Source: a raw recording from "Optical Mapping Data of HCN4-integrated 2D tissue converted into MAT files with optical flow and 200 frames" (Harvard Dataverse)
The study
The deposit holds 25 high-speed optical mapping recordings of cultured 2D cardiac tissue described as HCN4-integrated (HCN4 is a pacemaker channel), processed in Matlab with optical flow (not shown here). The project README lists neonatal rat ventricular cardiomyocytes and calcium imaging; both are inferred to apply.

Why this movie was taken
No reason is recorded for this recording; nobody chose it for its content and it may be uneventful. File-name code 3 is undocumented (inferred: dish or camera position); movies sharing a code are mostly likely repeats of one tissue. Single panel. Grey is the authors' normalised signal, brighter meaning higher intracellular calcium (inferred), at fixed contrast from -0.4 (black) to 1.0 (white). It shows change over time, not anatomy or single cells. A 3 x 3 pixel spatial filter is listed. The baseline was removed, apparently by a temporal high-pass filter, so darkening after a bright phase and slow recovery can be artefacts; dark grey can be resting tissue or no tissue. The 300 frames are means of stored-frame pairs (201-800 of 4,000), 164 x 164 px enlarged 2x. Frame rate, scale, indicator, HCN4 cell locations, and any pacing or drug are unknown.

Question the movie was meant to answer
None is stated; a neutral one is whether, where and how the signal changes across the field over time.

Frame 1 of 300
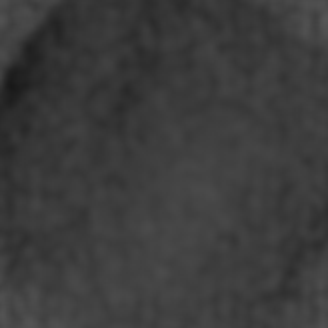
The tissue is a cultured sheet of cardiac cells, probably neonatal rat ventricular myocytes, joined by gap junctions so that excitation in one cell can depolarise its neighbours. In such myocytes, depolarisation opens L-type calcium channels, and the entering calcium triggers a larger release from the sarcoplasmic reticulum through ryanodine receptors. SERCA and the sodium-calcium exchanger then clear the calcium, so each beat crosses the sheet as a wave of rising and falling cytosolic calcium. HCN4 carries the funny current, an inward current activated by hyperpolarisation that can push resting cells towards threshold. Cells expressing it could act as a local pacemaker, but their position here is unknown. The recording can show whether waves arise, where they enter and how they spread, though not whether HCN4 or an external stimulus starts them.

At this moment the sheet appears to be between beats, with calcium low: the signal lies close to or slightly below its zero level nearly everywhere, and no wavefront is visible. The darker band along the upper-left margin may mark the tissue border or cells whose previous transient has just ended, but baseline filtering could also produce it, and one frame cannot separate these.

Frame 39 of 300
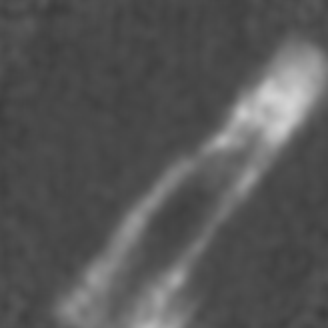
A new beat has started inside the sheet, and excitation is spreading outward from a focus. Calcium first rises in a small oblong patch of cells just below the centre (frame 26). By frame 33 the patch has opened into a narrow ring, and by frame 39 its ends reach the lower margin and almost the upper-right one, while its flanks have moved apart only a little.

This strong directionality suggests aligned myocytes: in other cardiac cultures, excitation travels fastest along the long axis of aligned cells [PMC4459200], with fewer junctions to cross than sideways. Faster travel would also make the active band wider at the leading ends than on the flanks, as seen here. The cells between the flanks are already back near baseline, probably through calcium clearance, though filtering may exaggerate the drop. An HCN4-driven pacemaker or a local stimulus could both produce such a focus.

The dark upper-left band faded before this beat, so it was a passing state of the signal. It says nothing either way about whether the tissue ends there.

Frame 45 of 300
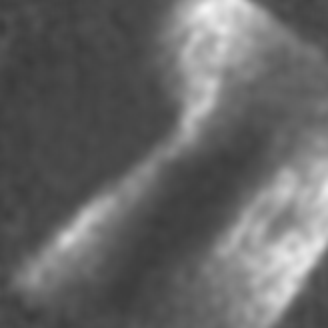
The beat is now running around the edges of the sheet faster than it crosses the middle. After its upper-right end reached a straight diagonal limit, calcium activation fanned sideways along that limit to the top of the field and down the right side. The corner beyond stays unactivated, so it is probably past the tissue edge or non-conducting. A similar limit appears at lower right by frames 44 and 45.

On the right, the slow flank and a lobe from the lower end closed around a pocket of resting cells, which has nearly filled. Streaks there run parallel to the original long axis, supporting aligned myocytes. The left flank still creeps sideways as a narrow band, slowest at its waist, whereas the upper lobe is broad. Cells near the margin may therefore be oriented differently or better coupled, though this is a guess.

Cells in the upper right, bright at frame 40, have largely dimmed by frame 45, consistent with calcium clearance, and none in the central wake has visibly re-excited.

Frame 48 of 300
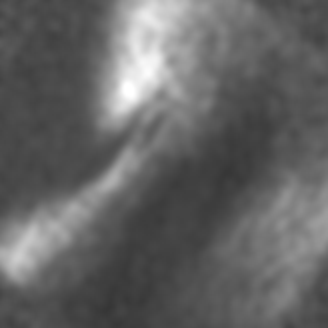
The beat is now overtaking its own slow flank. Excitation that went around the top has turned back toward the lower left, roughly parallel to the original long axis, and its tip advances several times farther than the flank creeps sideways. This return to fast travel along the same axis supports aligned myocytes, so this stretch needs no specially coupled margin cells. Between the new lobe and the flank lies a wedge of cells not yet activated. By frame 48 a thin streak of raised calcium has cut off a narrow slit of it, probably because excitation runs along strands before crossing between them.

The flank's lower end has reached the left side of the field and widened there. On the right, the enclosed pocket filled by frame 46, and calcium then fell across that region with no new wave emerging. Fronts that meet usually extinguish each other because the cells behind each are refractory, which fits here. The lobe's greater brightness need not mean more calcium, since the signal is normalised.

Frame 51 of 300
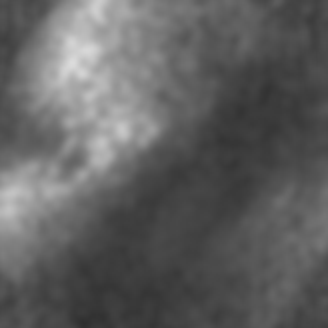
The upper lobe has now met the slow flank, and the two have become one broad front closing on the last resting cells at upper left. The slit fills by frame 49 and most of the wedge by frame 50. The junction is ragged: at frame 51 a thin streak parallel to the long axis fences off a small, still dim pocket, probably because strands fire slightly before their neighbours. Calcium stays low in the wake behind the junction, so the collision sends nothing back, as expected if those cells are refractory.

Meanwhile the lobe's left face keeps advancing at a fairly steady pace of about a sixteenth of the field width per frame, quickening only slightly by frame 51, although its tip has nearly stalled. Fast travel is therefore not confined to the long axis. Excitation may be entering successive strands from the top, or sideways coupling may be better here than around the focus. The flank's lower end has also climbed along the left side, leaving a bay of unactivated cells between it and the lobe. Calcium continues to fall at lower right.

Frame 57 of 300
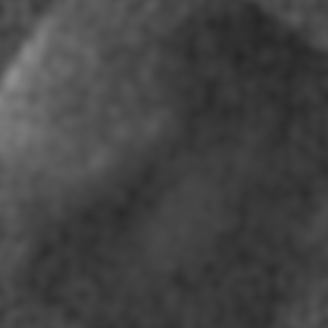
The beat has run out of resting tissue and is ending at upper left. The cells in the bay and the small fenced-off pocket largely activate by frame 52, as the lobe and the flank's lower end close on each other. The front then stops along a straight diagonal limit, and the corner beyond never activates, so excitable tissue probably ends there. The dark band of frame 1 was probably the wake of a previous beat ending beside the same limit.

Signal peaks along this limit at frame 53. Border cells have no neighbours ahead to depolarise, so they may fire nearly together, but normalisation could also raise the peak.

Calcium then falls everywhere, with a faint rim in the last-activated cells by frame 57, as expected if SERCA and sodium-calcium exchange clear each region in activation order. No wave returns, consistent with refractory tissue behind the front. The upper-right corner now looks brighter only because the neighbouring tissue has dropped below it, possibly exaggerated by filtering.

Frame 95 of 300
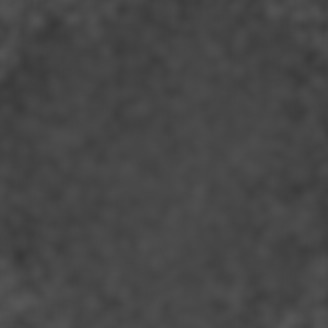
The sheet finishes its calcium transient and settles into diastole, with no new wave at any point. The last-activated cells at upper left lose most of their signal by frame 63, keeping only a faint rim at the border, and that rim is gone by frame 70. The signal then dips below zero and recovers slowly. This trough passes to the upper-left border last, while the central cells, which fired first, are already nearer baseline. Clearance by SERCA and sodium-calcium exchange should follow this order, but the dip itself may be a filtering artefact.

The corners barely change while neighbouring tissue dips, supporting non-conducting or cell-free borders. The dark upper-left band at frames 70-76 resembles the one at frame 1, strengthening the view that an earlier beat ended there.

By frame 95 the sheet is nearly uniform and has probably regained excitability. Any HCN4 current slowly depolarising pacemaker cells now would be largely invisible in a calcium signal.

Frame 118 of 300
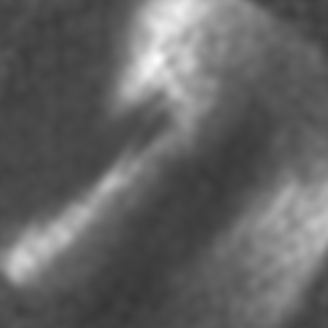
The sheet fires a second beat from the same focus and along almost the same route, confirming that its cells had recovered excitability. Calcium rises in an oblong patch just below the centre, faintly at frame 97 and clearly by frame 99, opens into a ring by frame 103 and runs quickly along the long axis to the lower margin by frame 107. By frame 114 excitation has turned along the upper-right border and enclosed the resting pocket on the right, which has activated by frame 118.

The present pattern closely matches frame 47, giving a beat interval of about 71 frames. Even the slit between the returning upper lobe and the slow flank recurs, so the route is probably set by fixed cell alignment and coupling rather than chance. The corners again stay unactivated.

A focus arising in a quiet sheet argues against a wave circulating within the field. A steady HCN4-driven pacemaker or regular local stimulation would fit equally well.

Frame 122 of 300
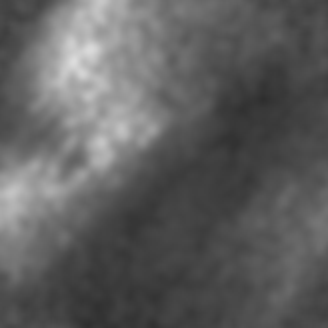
The second beat is now closing on the last resting cells at upper left, retracing the first. The lobe returning around the top closes the narrow slit by frame 120 and most of the wedge by 121, merging with the slow flank. A small dim pocket persists at the junction in frame 122, behind a thin streak parallel to the long axis, much like the one at frame 51. Its cells fire about half a frame after their surroundings and also peak lower. Its recurrence makes a lasting local feature likely, such as strands poorly coupled sideways, or fewer active or well-loaded cells.

The lobe's tip again nearly stalls after frame 120, while its left face keeps the same fairly steady pace as in the first beat, quickening slightly only at the end. The flank's lower end climbs the left side, leaving a narrowing bay.

Calcium keeps falling at lower right and nothing re-excites the wake, consistent with refractory cells. The match to frame 51 puts this stage 71 frames after the first beat's, and the same delay holds across the whole sheet, so timing is set at the focus rather than by slower conduction.

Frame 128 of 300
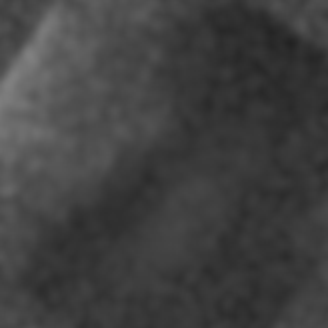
The second beat ends where the first did, by running out of excitable tissue at upper left. The last strip of cells beside the diagonal border activates almost together by frame 123, and the bay and small dim pocket largely fill in the same step. The front gains most of its speed only over roughly the last sixth of the field, so an end effect is likely: in other excitable tissue, converging fronts speed up locally [PMC6062105], and near a sealed edge fewer resting cells ahead drain the current.

Signal peaks at the border at frame 124, then fades to a faint rim by frame 128. Recurrence makes random noise unlikely, but normalisation could still exaggerate the peak in both beats. Each step comes about 71 frames after its counterpart.

Nothing re-excites behind the front, consistent with refractory cells. The earliest-firing central strip looks slightly nearer baseline than its surroundings, but its calcium signal is weak throughout and its dip is therefore shallow, so this alone does not show earlier recovery.

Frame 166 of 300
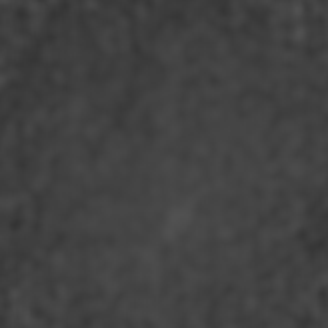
The sheet clears its second calcium transient, rests, and may be starting a third beat. Calcium has fallen at the upper-left border by frame 141, leaving the same late trough as after the first beat. The trough fades through frame 153 and is nearly gone by frame 160. Last-activated cells again lag the central ones, consistent with local clearance by SERCA and sodium-calcium exchange, although filtering may create the undershoot.

This trough trails its first-beat counterpart by about 71 frames. The dark band at frame 1 fits one cycle earlier still, so an unseen preceding beat probably belonged to the same rhythm.

At frame 166 a faint oblong patch of cells just below the centre rises slightly above its surroundings, where both earlier beats began and close to when a third is due. It barely exceeds the background texture, so this onset is provisional. Repeated firing from one site would suit an HCN4-driven pacemaker, but regular local stimulation equally well.

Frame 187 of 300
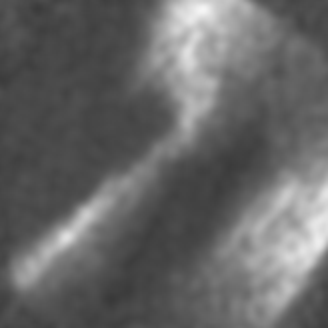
The sheet fires its third beat from the same focus: the faint patch at frame 166 was a real onset. It strengthens by frame 169 and opens into a ring by frame 173, about 70 frames after the second beat's ring. The interval is slightly under the 71 frames between the first two beats, so the rhythm is nearly but not exactly regular.

At frame 173 excitation leaves the ring as thin prongs along the long axis, one at each end, and these broaden by frame 177. The tips advance several times farther than the flanks, probably because a few strands fire first and then recruit their neighbours. Weak side-to-side coupling may therefore add to cell alignment here.

By frame 183 activation has fanned along the upper-right border. By frame 187 the right-hand pocket has largely activated, the lobe is turning back from the top, and the left flank still lags. A narrow tongue already points lower left, where the earlier returns ran. This repeatability favours fixed tissue structure. A single slightly shorter interval cannot yet separate a cellular pacemaker from external stimulation.

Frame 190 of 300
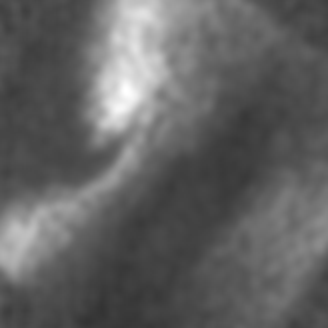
The third beat is closing its wedge of resting cells at upper left, as the lobe returning from the top joins the slow flank. The lobe's tip runs fast toward lower left along the long axis through frame 189, then slows. A streak of raised calcium again cuts off a narrow slit at frame 189, most of which fills by frame 190. This matches frames 48-49 and 118-120, so the interval remains about 70-71 frames and the slit looks like a fixed feature of strand coupling.

The wedge's apex retreats far faster than the open flank creeps sideways. Apex cells lie between two active edges and probably receive current from both; in other cardiac tissue, such concave fronts speed up. This could explain the filling without better sideways coupling there.

The flank's lower end broadens and climbs the left side. Calcium falls markedly at lower right, and no cells visibly re-excite in the wake, consistent with refractoriness.

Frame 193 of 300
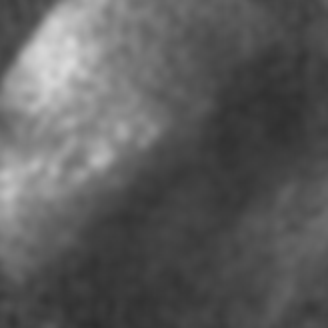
The third beat is running out of resting tissue at upper left, as the first two did. Excitation sweeps left from the returning lobe and reaches nearly the whole diagonal border by frame 193, stopping there while the corner beyond stays unactivated. The flank's lower end meets the lobe, leaving only a dim notch of late cells at the left side.

The lobe's left face advances steadily at first and roughly doubles its speed only in the last step or two, close to the border, where its edge also looks more diffuse. Cells across the final strip are probably firing almost together. The timing suits an effect of the tissue edge or of converging fronts, although frame averaging adds blur.

The small pocket at the junction is again fenced off at frame 192 and still dimmer than its surroundings at 193. Its cells lag by only about half a frame and also reach a lower peak, so part of the dimness is weak signal rather than delay. Its third appearance, about 70 frames after the second, supports a lasting local feature such as weak coupling or fewer active cells. Calcium keeps falling at lower right, and nothing re-excites the wake.

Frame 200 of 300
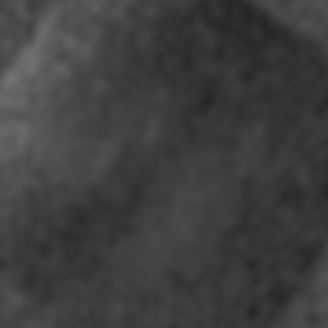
The third beat ends at upper left, where excitation runs out of resting cells, and the whole sheet moves into recovery. The late notch on the left side and the small junction pocket largely fill by frame 194, as signal peaks along the diagonal border. The brightest stretch shifts down the border by frame 195, so these cells fire in a quick sweep rather than quite together. This peak comes 70-71 frames after the second, and its third appearance favours a fixed edge effect, although normalisation may exaggerate it.

Calcium then falls steeply by frame 197 and more gradually afterwards, leaving a faint border rim by frame 200. Such slowing fits SERCA and sodium-calcium exchange removing calcium more slowly as its level drops, though filtering also shapes the decay. The earliest-firing central strip is nearer baseline than the darker tissue on either side. Early recovery may contribute, but these cells give a weak signal in every beat and so dip less, which exaggerates the difference. No wave returns from the border, consistent with refractory cells behind it.

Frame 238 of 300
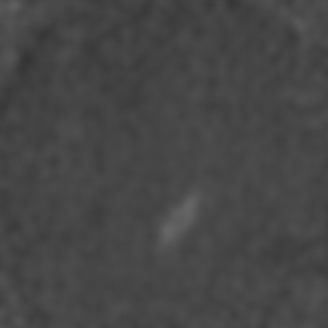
The sheet completes its recovery from the third beat, and the same focus begins a fourth. Calcium signal at the upper-left border falls from a rim to a dark trough by frame 213, which fades through frame 225. The fall quickens again after about frame 203 instead of levelling off, so it is not simple clearance towards rest, and filtering probably shapes the dip. The central cells are again ahead, consistent with local clearance in activation order, though their weak signal exaggerates the lead.

By frame 232 the sheet is nearly uniform, with no clear rise at the focus. At frame 238 a small oblong patch of cells just below the centre has raised calcium, slightly less than 70 frames after the same stage of the third beat. Its long axis already matches the fast direction, so the first current probably spreads along aligned strands before crossing between them.

The flat signal beforehand does not exclude a pacemaker: HCN4 current would slowly depolarise the membrane without necessarily raising calcium until threshold. Local stimulation could also start a beat here. The rest of the sheet is still quiet, so the focus does not depend on a wave arriving from elsewhere in the field.

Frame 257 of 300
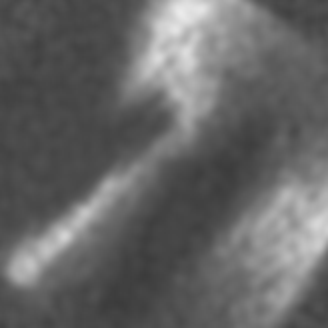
The fourth beat spreads from the same focus along the established route, so the sheet has conducted every beat so far without a visible block or change of path. The patch opens into a ring by frame 241, and thin prongs leave both ends by frame 244. At frame 247 the upper end consists of roughly parallel streaks that merge into a broad front by frame 251, again suggesting that a few aligned strands fire first and recruit their neighbours.

Activation then fans along the upper-right border. The right-hand pocket, still partly resting at frame 254, has largely filled by frame 257, while the lobe turns back from the top, as it did about 69 frames earlier.

The signal is several times weaker at the focus and the slow flank's waist than in the broad lobes, and across the sheet weak signal goes with slow spread. Cells there may be heavily loaded by resting neighbours, or there may be fewer active or well-loaded cells; normalisation could add to the difference, but blurring of a narrow band is unlikely to account for it. Dimming inside the ring need not mean that those cells are excitable again.

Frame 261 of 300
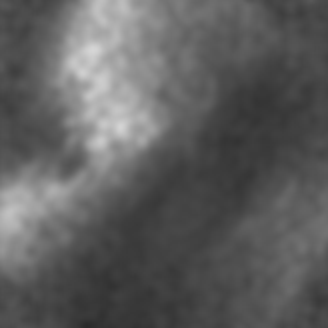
The fourth beat is closing its wedge of resting cells at upper left, as the lobe returning from the top merges with the slow flank. A streak of raised calcium parallel to the long axis cuts off a narrow slit at frames 258-259, most of which fills by 260. By frame 261 the wedge has filled apart from the small junction pocket, while the bay beyond it on the left is still largely resting. Slit cells fire about a frame after their neighbours at similar strength, a true delay that fits weak sideways coupling. The pocket's shorter lag and weaker signal are less specific.

The lobe's tip shortens its steps while its left face keeps a fairly steady pace, and signal falls from a compact peak at frame 259 to a broader, mottled front. Cells behind the front are already clearing calcium.

These steps come 69-70 frames after the third beat's. The interval has therefore shortened slightly with each beat, from about 71 to 70 to 69 frames, by the same amount across the sheet. Nothing visibly re-excites the wake, consistent with refractory cells. A slowly quickening focus suits a cellular pacemaker, HCN4-driven or not, better than stimulation at one fixed rate, though a stimulus of changing rate cannot be excluded.

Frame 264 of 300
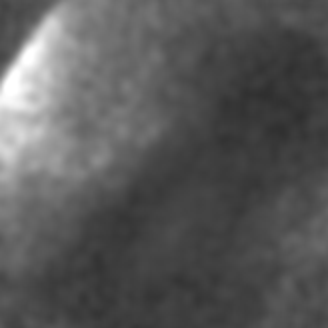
The fourth beat ends where the others did, as excitation uses up the last resting cells at upper left. The lobe's left face sweeps most of the way to the diagonal border by frame 262, while calcium is already rising in the bay ahead of the flank. The bay and junction pocket largely fill by frame 263. The signal at the border then climbs further, its brightest stretch extending downward by frame 264, as in the third beat 69-70 frames earlier.

The brightest border patch has a sharp lower edge and a small dim spot inside, both staying in place from frame 263 to 264. A travelling front would shift them, so part of the peak probably reflects fixed local differences in the cells, dye or normalisation, and not only an edge effect on conduction.

Cells behind the border are clearing calcium, and none visibly re-excites, consistent with refractoriness. The corner again stays inactive.

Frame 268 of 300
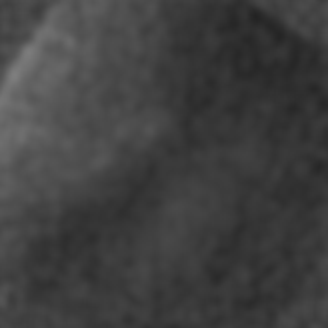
The fourth beat passes into recovery, with cells clearing calcium in roughly the order they fired. Signal at the upper-left border falls by nearly half between frames 264 and 266, then declines more slowly to a faint rim by frame 268. As before, this slowing fits SERCA and sodium-calcium exchange working on a shrinking calcium load, though filtering also shapes it. The border cells and the neighbouring bay fall by similar fractions, so the border keeps its proportional lead and need not clear calcium any differently.

The small dim spot near the border, and the dim band below it, stay in place as the signal around them falls through frame 267, and the spot is still faintly visible at 268. This strengthens the case for fixed local differences in cells or dye there.

Residual calcium signal at lower right also fades. The inactive upper-right corner again stands out as adjacent tissue drops below it. The earliest-firing central strip is nearer baseline, although its weak signal and shallow dip exaggerate this. Nothing visibly re-excites, consistent with refractory cells behind the front.

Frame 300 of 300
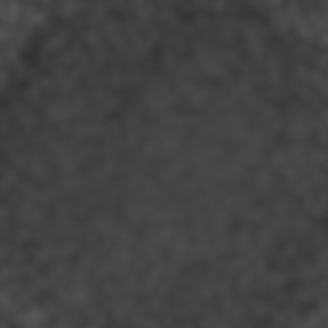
The sheet completes its fourth recovery and ends the recording at rest, before a fifth beat is due at around frame 305-306. The last-activated cells at upper left lose most of their rim of calcium signal by frame 273. The trough that follows then passes from the upper middle of the sheet to the diagonal border by frame 284, fading to near uniformity by frames 295-300. Troughs thus follow activation order, which suits local clearance by SERCA and sodium-calcium exchange. The depth of each dip, however, scales closely with the size of the local peak, so the undershoot is probably largely a filtering artefact, and the pale strip along the long axis partly reflects weak signal there.

At frames 273-279 the lower-right corner stands out from the dipping tissue beside it, as the upper corners do. The limits of activation are straight and form two roughly perpendicular pairs, as the edges of a square sheet would.

No wave remains in the field, so the next beat would need a new start. Four beats from one focus, at intervals shortening from about 71 to 69 frames, establish a stable origin and route. The drift fits a spontaneous pacemaker better than fixed-rate stimulation, but does not show that HCN4 drives it, since unmodified neonatal myocytes can also beat spontaneously.

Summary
The tissue is a sheet of coupled cardiac cells, probably neonatal rat ventricular myocytes. In such cells, each beat opens L-type calcium channels, the sarcoplasmic reticulum releases calcium, and current through gap junctions excites the neighbours. The sheet starts at rest, with a dark upper-left band (frame 1) that is probably the wake of an unseen beat. It then fires four times from one oblong focus just below the centre, with calcium visible there by about frames 26, 97, 166 and 237. The intervals shorten slightly, from about 71 to 70 to 69 frames. Each wave runs quickly along one axis, probably that of aligned cells, and creeps sideways. It fans along the upper-right border, turns back around the top, overtakes its own slow flank and ends at the upper-left border (frames 53, 124, 194-195, 264). Calcium then falls roughly in activation order, consistent with SERCA and sodium-calcium exchange, although the dip below baseline scales with the preceding peak and is probably largely a filter effect. No wake visibly re-excites, as expected of refractory cells, and the sheet is quiet again by frame 300.

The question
The movie clearly answers whether, where and how the signal changes. Calcium rises in four separate beats 69-71 frames apart, always from the same focus (frames 26, 97, 166-169, 237-238). It spreads as a ring elongated along one axis (33-39, 103, 173, 241-247), turns back around the top (48, 118, 187-190, 257-261) and finishes at upper left (53, 124, 194-195, 264). Quiet intervals (95, 160, 232, 300) argue against a wave circulating within the field. The movie only partly explains the cause. The interval drifts, and three other recordings with the same file code show the same focus and route at intervals of about 63 to 83 frames that also vary from beat to beat. This favours a spontaneous pacemaker over stimulation at one fixed rate, but does not show that HCN4 drives it, and a stimulus of changing rate remains possible. Without a known frame rate or scale, beat rate and conduction speed remain unknown, and filtering makes the late dips unreliable.

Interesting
1. A narrow slit and a small pocket fire late in every beat, behind thin active streaks (frames 48-51, 118-122, 189-193, 258-261). The slit lags its neighbours by about one frame at similar strength, which could mean weak sideways coupling between strands. The pocket lags by only about half a frame and also peaks lower, so fewer active or well-loaded cells could explain part of it. I am confident of the recurrence, moderately of the cause. Connexin-43 and actinin staining of the same dish, with voltage mapping, would test it.

2. The returning lobe's left face advances steadily, then speeds up over roughly the last sixth of the field before the upper-left border (50-52, 121-123, 191-193, 260-263). Converging fronts, which speed up locally in engineered excitable sheets [PMC6062105], a sealed edge or changed cell alignment could explain this. The late acceleration is clear, its cause uncertain. Pacing from other sites should abolish a convergence effect but leave a structural one.

3. The focus is fixed, its signal is already elongated along the fast axis (frame 238), and its rhythm slowly quickens. A small HCN4-rich cluster firing into aligned strands could do this, but so could spontaneous unmodified myocytes or, less simply, an electrode; I am unsure. Ivabradine slows HCN4-overexpressing stem-cell-derived myocytes [PMC8973792]. Checking stimulation records, applying ivabradine and staining for HCN4 at the focus would help separate them.

